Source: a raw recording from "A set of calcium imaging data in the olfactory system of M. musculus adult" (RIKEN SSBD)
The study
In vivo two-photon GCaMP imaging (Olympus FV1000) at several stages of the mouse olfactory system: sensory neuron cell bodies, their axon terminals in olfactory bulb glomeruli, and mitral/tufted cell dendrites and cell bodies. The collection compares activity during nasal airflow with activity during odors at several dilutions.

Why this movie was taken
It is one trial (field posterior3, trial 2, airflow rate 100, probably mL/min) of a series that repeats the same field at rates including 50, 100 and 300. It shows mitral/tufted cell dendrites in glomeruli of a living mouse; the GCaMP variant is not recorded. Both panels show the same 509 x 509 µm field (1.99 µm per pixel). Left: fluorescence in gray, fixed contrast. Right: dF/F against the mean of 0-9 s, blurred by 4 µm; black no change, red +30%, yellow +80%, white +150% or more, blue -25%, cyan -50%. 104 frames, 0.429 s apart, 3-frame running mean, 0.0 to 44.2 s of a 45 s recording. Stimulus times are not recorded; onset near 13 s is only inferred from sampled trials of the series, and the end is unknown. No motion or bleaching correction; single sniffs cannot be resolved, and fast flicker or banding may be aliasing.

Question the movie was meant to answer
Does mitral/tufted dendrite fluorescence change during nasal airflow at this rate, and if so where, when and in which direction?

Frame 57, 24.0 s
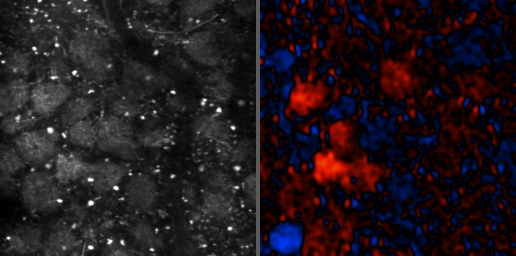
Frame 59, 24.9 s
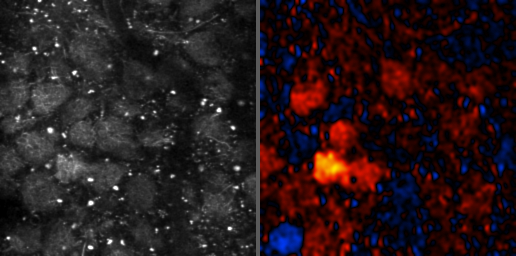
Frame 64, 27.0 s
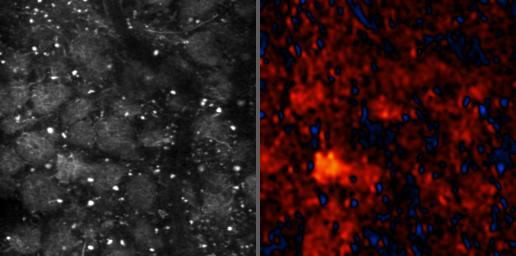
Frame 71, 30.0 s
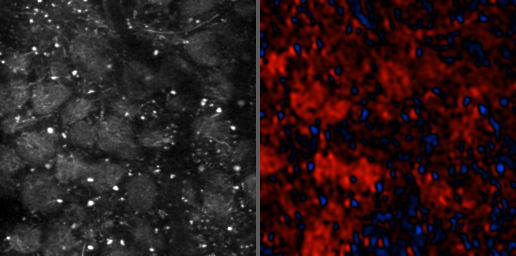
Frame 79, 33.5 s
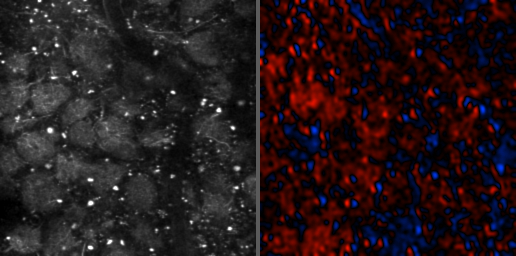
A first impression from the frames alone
One glomerulus responds far more strongly late, near the inferred flow end, than at onset. Frames: this tuft rises only to about 22% at onset, is near baseline through most of the flow period, then climbs from about 23.6 s to about 60% at 24.9 s and decays over several seconds. Most large onset responders show no comparable second burst. The notes report the same start time in five other trials. Inference: an off-preferring glomerulus, through release from inhibition, a pressure change as flow stops, or a changed breath. A mechanical off-signal in mitral/tufted dendrites would add a temporal code for airflow.

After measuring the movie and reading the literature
One glomerulus fires mainly when airflow appears to stop
In one imaged field of a mouse's smell centre, one dendrite cluster reacts weakly when air starts blowing into the nose but brightens strongly about ten seconds later, when the air has probably stopped, in all six trials examined; the stop time and the cause were not recorded.

What cannot be tested here comes first: flow duration never varied, and neither the valve nor breathing was recorded. The burst is seen; its link to flow end is inferred; its cause is untested.

Mitral and tufted cells carry the output of each olfactory glomerulus. Air alone seems to drive them, and here most glomeruli brighten near 13 s. The first reader noticed one that does most of its work later.

That is right. With a mask drawn from the other trials, the tuft rises 0.29 at onset, sits at baseline from 17 to 23 s, then climbs to 0.75 at 24.9 s. The late step is 0.65, against a largest pre-stimulus fluctuation of 0.07. Its surroundings rise 0.57 at onset, so the small onset bump may be borrowed from neighbours. The late rise beats the onset peak in 6 of 6 trials here, and in 0 of 14 onset-responding regions in any trial. Movement, saturation and repeated frames do not explain it; averaging limits timing to about 0.4 s.

It is one glomerulus in one field: six trials, not six animals.

Was it the end of flow? In both rate-300 trials some glomeruli stay bright for ten seconds, then fall: 7 and 8 of 14 drop by more than 0.15. The compact tuft breaks at 23.2-23.4 s, and the OFF tuft rises from 23.1-23.3 s. At rates 50 and 100 this marker fails, because little sustained signal remains, and in 50_3 the tuft's fitted start is early, 22.5 s. A fixed ten-second delay stays possible.

Why does it fire? A second glomerulus at the left edge is suppressed by about 10% and then overshoots by 24-33% in 6 of 6 trials, as release from inhibition would predict, although its timing scatters and is about a second late in 300_2. Against a general rule, a third, inhibited glomerulus recovers only slowly, from 23.5-25.2 s. The main tuft is not clearly below baseline, so inhibition there is a guess. A pressure drop, returning odor or a changed breath remain open. A general sniff burst fits poorly, though up to 6 of 14 regions also rise weakly at rate 50.

The nearest paper opened, PMC3578271, reports odor OFF glomerular regions (2% of 91) and varied duration to prove offset coding. What is left as new is airflow as stimulus and mitral/tufted dendrites as site. Clean-air suppression and offset sniff bursts are also published. The likely source, Iwata 2017, could not be opened and may plot these trials, so novelty is provisional.

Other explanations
1. Fixed-delay response about 10.5 s after onset. Not excluded: duration never varied. Against: coincidence with the collapse in 2/2 rate-300 trials. About 0.12.
2. Altered breath or sniff burst at flow end. PMC3610170 reports sniff bursts and apparent responses at odor offset in awake mice. Against: late rise exceeds onset in 0 of 14 onset responders in every trial, and 7-8 of 14 fall at rate 300. For: up to 6 of 14 rise weakly at rate 50. A glomerulus-specific breath effect is untested. About 0.15 as cause.
3. Sensory drive from pressure drop, expired air, or return of resident odor, humidity or CO2. Untested; needs sensory-terminal imaging. A burst that grows with rate is not seen: 0.87 at 50, 0.59-0.75 at 100, 0.43 and 0.67 at 300; n is 1, 3, 2 and trial order is unknown. About 0.3 as cause.
4. Motion, focus or display artefact. Registration, shape, and opposite signs in neighbours speak against it. Below 0.02.
5. Slow field-wide rise. Whole field rises about 0.1 at 50/100 but falls at 300 while the tuft rises. Below 0.05.
Processing: the 3-frame running mean can smear or advance timing by about 0.4 s, and dF/F against 0-9 s sets the zero; neither can create a 0.34-0.69 step in one tuft, since it is present in the raw gray panel. Single-plane imaging may mix adjacent tufts or depths.

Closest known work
NEAREST, opened: PMC3578271, OFF and INHIBITED responses in mouse juxtaglomerular neurons and glomerular regions by in vivo two-photon imaging; 2% of 91 responding glomerular regions were OFF, and varied durations showed that OFF cells follow odor offset. Same: rare OFF glomeruli beside many ON ones. Left as new: airflow without deliberate odor, in mitral/tufted dendrites, one strong and one weaker glomerulus in one field, without the duration test that paper had.
PMC8127944 (opened): extends its response window 1 s past plume end, citing excitatory rebound of tufted cells after inhibition (Cavarretta 2018, not opened).
PMC6597857 (opened): some tufted and few mitral cells suppressed by inhaled clean air; no offset burst in passages read.
PMC3610170 (opened): sniff bursts at odor offset; supports the breathing rival.
PMC3027679 (opened): deodorized flow changes mitral/tufted activity in rat; no OFF response in passages read.
PMC8059884 (opened): diverse glutamate drive onto mitral/tufted tufts; odor.
PMC8691435 (opened): clean-air responses in honey bee; offset not found by word search.
PMC13116878 (opened): summarises airflow responses.
Iwata 2017: not available.

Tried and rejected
Motion: registration shows no jump. Neighbour bleed-through: the compact tuft next door is falling then in 5 of 6 trials (step -0.02 in 50_3). Field-wide rise: surround subtraction leaves 0.40-0.68. Selection bias: mask built from the other trials. Growth of burst with rate: not seen, too few trials to call a decrease. Within-tuft pixel correlation of onset and burst -0.24 to 0.29: uninformative about cell identity. Flow-end marker at rates 50/100: failed, sustained signal too small. My first draft said the bottom-left tuft recovers from the same moment in all trials and that frame differences are at least 2; a check gives 23.5-25.2 s and 1.6. Its overconfident probabilities were also lowered.

